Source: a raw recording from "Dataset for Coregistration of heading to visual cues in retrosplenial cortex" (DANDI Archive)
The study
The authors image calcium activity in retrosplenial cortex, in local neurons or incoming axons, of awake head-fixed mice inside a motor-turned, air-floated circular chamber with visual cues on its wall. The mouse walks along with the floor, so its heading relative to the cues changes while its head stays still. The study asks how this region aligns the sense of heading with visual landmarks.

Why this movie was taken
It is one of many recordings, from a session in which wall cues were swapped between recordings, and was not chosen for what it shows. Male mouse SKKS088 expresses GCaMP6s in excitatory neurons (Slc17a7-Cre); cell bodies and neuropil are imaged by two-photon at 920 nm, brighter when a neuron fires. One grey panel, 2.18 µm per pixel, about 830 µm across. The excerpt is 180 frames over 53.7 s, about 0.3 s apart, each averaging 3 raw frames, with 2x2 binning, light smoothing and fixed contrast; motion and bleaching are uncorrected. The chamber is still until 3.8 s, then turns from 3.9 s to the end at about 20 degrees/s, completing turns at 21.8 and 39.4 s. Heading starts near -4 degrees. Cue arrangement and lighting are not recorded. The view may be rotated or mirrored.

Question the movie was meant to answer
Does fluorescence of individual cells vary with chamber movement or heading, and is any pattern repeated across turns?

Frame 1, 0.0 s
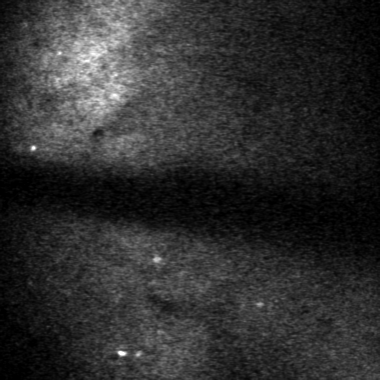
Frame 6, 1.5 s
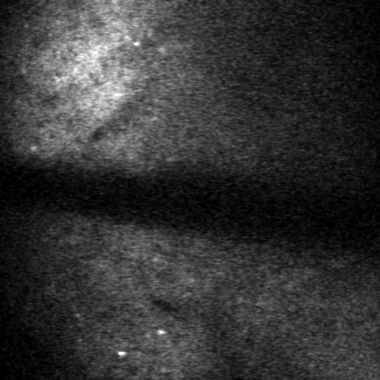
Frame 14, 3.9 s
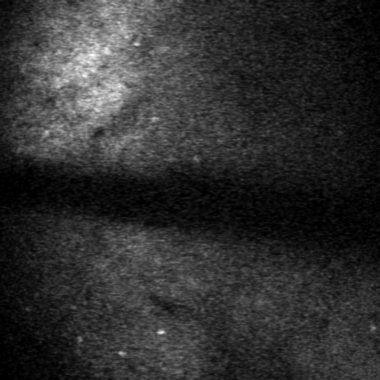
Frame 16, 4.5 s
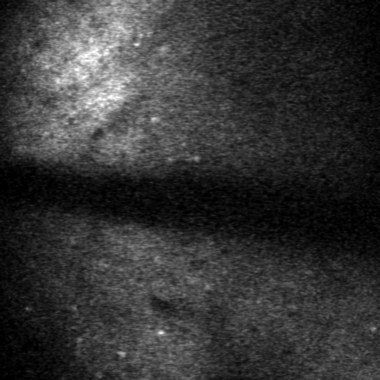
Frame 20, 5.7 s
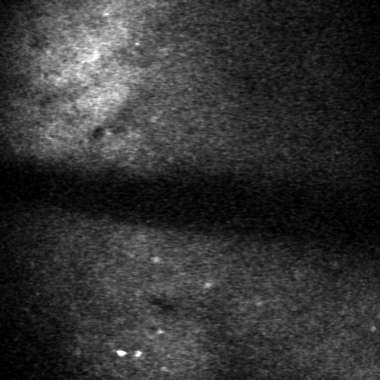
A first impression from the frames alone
Two sets of cells seem to swap over tens of seconds, with early cells returning after about 40 s. The marginal patch neuron and the persistent neuron are both bright within the first 6 s, largely absent or faint for over 30 s, then both bright again from about 40-41 s. The cell nearest the large vessel and the main strong-patch neuron do roughly the reverse: prominent, with gaps, from about 7 to 37 s, then faint or dark. The notes describe each cell separately but not this joint pattern, which does not follow the 18 s lap. It could be a slow change of population state (arousal, engagement), and would explain why most heading predictions failed on lap three. The main rival is a slow axial drift that brings the starting plane back at the end.

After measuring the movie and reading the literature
Two cell groups swap, then swap back
In one recording from a mouse's navigation cortex, 12 of 22 cells that were bright in the first seconds went dark for about half a minute and brightened again at the end, while a few others did the reverse; the swap matches two stretches when the image was unusually steady, but this did not repeat in five other recordings.

Three things stand against a strong claim. The swap returns once, in one movie. Stillness did not recall early cells in any of five other movies. And axial position, the reader's own refuting test, cannot be measured because there is no z-stack.

The swap itself is real in the pixels. After registration, the marginal patch cell and the persistent cell are bright at 0-6 s, low for about 30 s and bright again from about 40 s. The cell nearest the vessel and the main patch cell do the reverse; the small-vessel cell only weakly. Beyond these five, 22 of 88 ROIs were active at 1-5 s; none was raised at 7-37 s and 12 were raised after 48 s, against 6 of 66 others. Shifting each cell's later trace independently gives about 2 rather than 11 by the same kind of count. General co-fluctuation is ordinary: every movie exceeds that null.

The early group is on in the two longest stretches without image jerks, 0-6.9 and 46.2-53.7 s. Its mean correlates -0.77 with jitter density, and -0.84 in held-out time. The chamber rests in the first stretch but turns in the second, and headings differ. That suggested a quiet animal. But between 8 and 46.5 s the relation is absent (r=-0.28), 6 of 22 early cells rise at 40-43 s with jitter high, and short pauses do not recruit them. In rec_16005535, the same field, a later steady window recalled 0 of 13 early cells. A behavioural state remains the likeliest cause, but it is inferred, and a slow state unrelated to stillness fits too.

Processing: averaging three frames, binning and fixed contrast apply equally to all frames and cannot make groups change in opposite directions. The excerpt matters more: it is 54 s of a longer recording and happens to hold two steady stretches at its ends, so the apparent 40 s return may be a choice of window. Uncorrected axial motion could contribute. Texture outside cells follows the swap (r=0.78), and undetected bright spots do so strongly; sub-threshold activity would do the same. Vessels and dark spots change little, and the marginal cell vanishes fully, so a shift of a few microns is possible but is less likely to be the whole cause.

The source text read does not analyse this. Powell et al. 2020 already describe neighbouring RSC excitatory cells facilitated and suppressed by running. What is left as new is one return during chamber rotation, which needs the mouse's video and a z-stack.

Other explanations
1. Axial plane shift returning to the starting plane (about 25%). It cannot be tested properly: no z-stack, no structural channel. For: texture outside detected cells is more alike between the two bright-early windows (0.95-0.96) than with mid-movie (about 0.90-0.94), and block-to-block texture similarity follows activity similarity, r=0.78, which is what the reader listed as refuting. Undetected bright spots agree 0.65 early-late against 0.21 with mid; dark spots 0.971 against 0.925, with 0.957 mid-mid. The quiet-minus-mid map outside cells repeats weakly (r 0.29) and is symmetric (skew -0.05). Sub-threshold activity and neuropil could also do this. Against: dark-spot change is small and the small vessel's darkness (51-54%) and texture contrast (0.98-1.02) hold; the marginal cell falls from 1.6-1.8 times surround to 0.92-0.98; cells return at different times (half-rise 45.9-52.2 s).
2. A slow population state not tied to body stillness, including unrecorded lighting (about 20%). It fits the failure of stillness elsewhere; nothing here separates it.
3. Independent bursts coinciding by chance, one return in one movie (about 6%). Shift and split tests oppose it.
4. Heading (about 3%). One-cycle R2 at most 0.06, not significant. A half-turn component in the early group is small (R2 0.17) but exceeded all 500 phase-randomised traces for the group mean; under three laps, tested post hoc.
5. In-plane drift or bleaching (about 1%). Slow x or y against group signals |r| at most 0.16; jitter frames dim mid-movie cells (-8.6 +- 4.3), opposite to the effect; early cells return.

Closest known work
PMC7438634 (Powell et al. 2020), passages read, a check: the nearest. In mouse RSC 25.9% of CaMKII neurons correlated positively and 17.1% negatively with run speed in darkness, neighbours behaving oppositely, with high stability across sessions in many neurons. Same: area, excitatory cells, opposed subsets. Differs: treadmill speed measured; here a motor-turned chamber and inferred behaviour. Left as new: only that the early group returned while the surround was turning, once in one movie.
PMC5557927 (Mao et al. 2017), passages read, a check: RSC place-like sequences on a treadmill; the passages read do not describe a rest-active group.
PMC7318612 (Ryan et al. 2020), passages read, a check: axial shifts of several microns occur in behaving mice; somata of about 10 um change relatively little. Bears on the axial rival.
PMC8823706 and PMC9761682, abstracts only, a check: angular velocity cells and multidirectional RSC cells; relevant only to the heading rival.

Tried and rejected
- My own first claim that no other movie has a second comparably steady window was made from plots and was wrong; measured in a check, two do, and early cells do not return there.
- Stillness as a general trigger: failed in 5 of 5 other movies.
- Jitter coupling inside 8-46.5 s: not significant for the early group.
- Event-locked responses to single jerks: 5 of 88 ROIs rise by more than 0.5 z (null 95% 1); median change within the null.
- Half-turn tuning: small, post hoc.
- In-plane drift: no correlation.
- Similarity to rec_16005535's plane as an axial gauge: 0.745-0.789 in 2-5 s blocks; the two steady windows differ (0.777 and 0.745-0.750); weak evidence either way. That recording's depth offset is unknown, so it is not a calibrated control.
- Matching cells to rec_16005535: 16 matched, rank correlation of jitter coupling 0.47, p 0.06.
- First registration script failed on a library argument, rewritten.

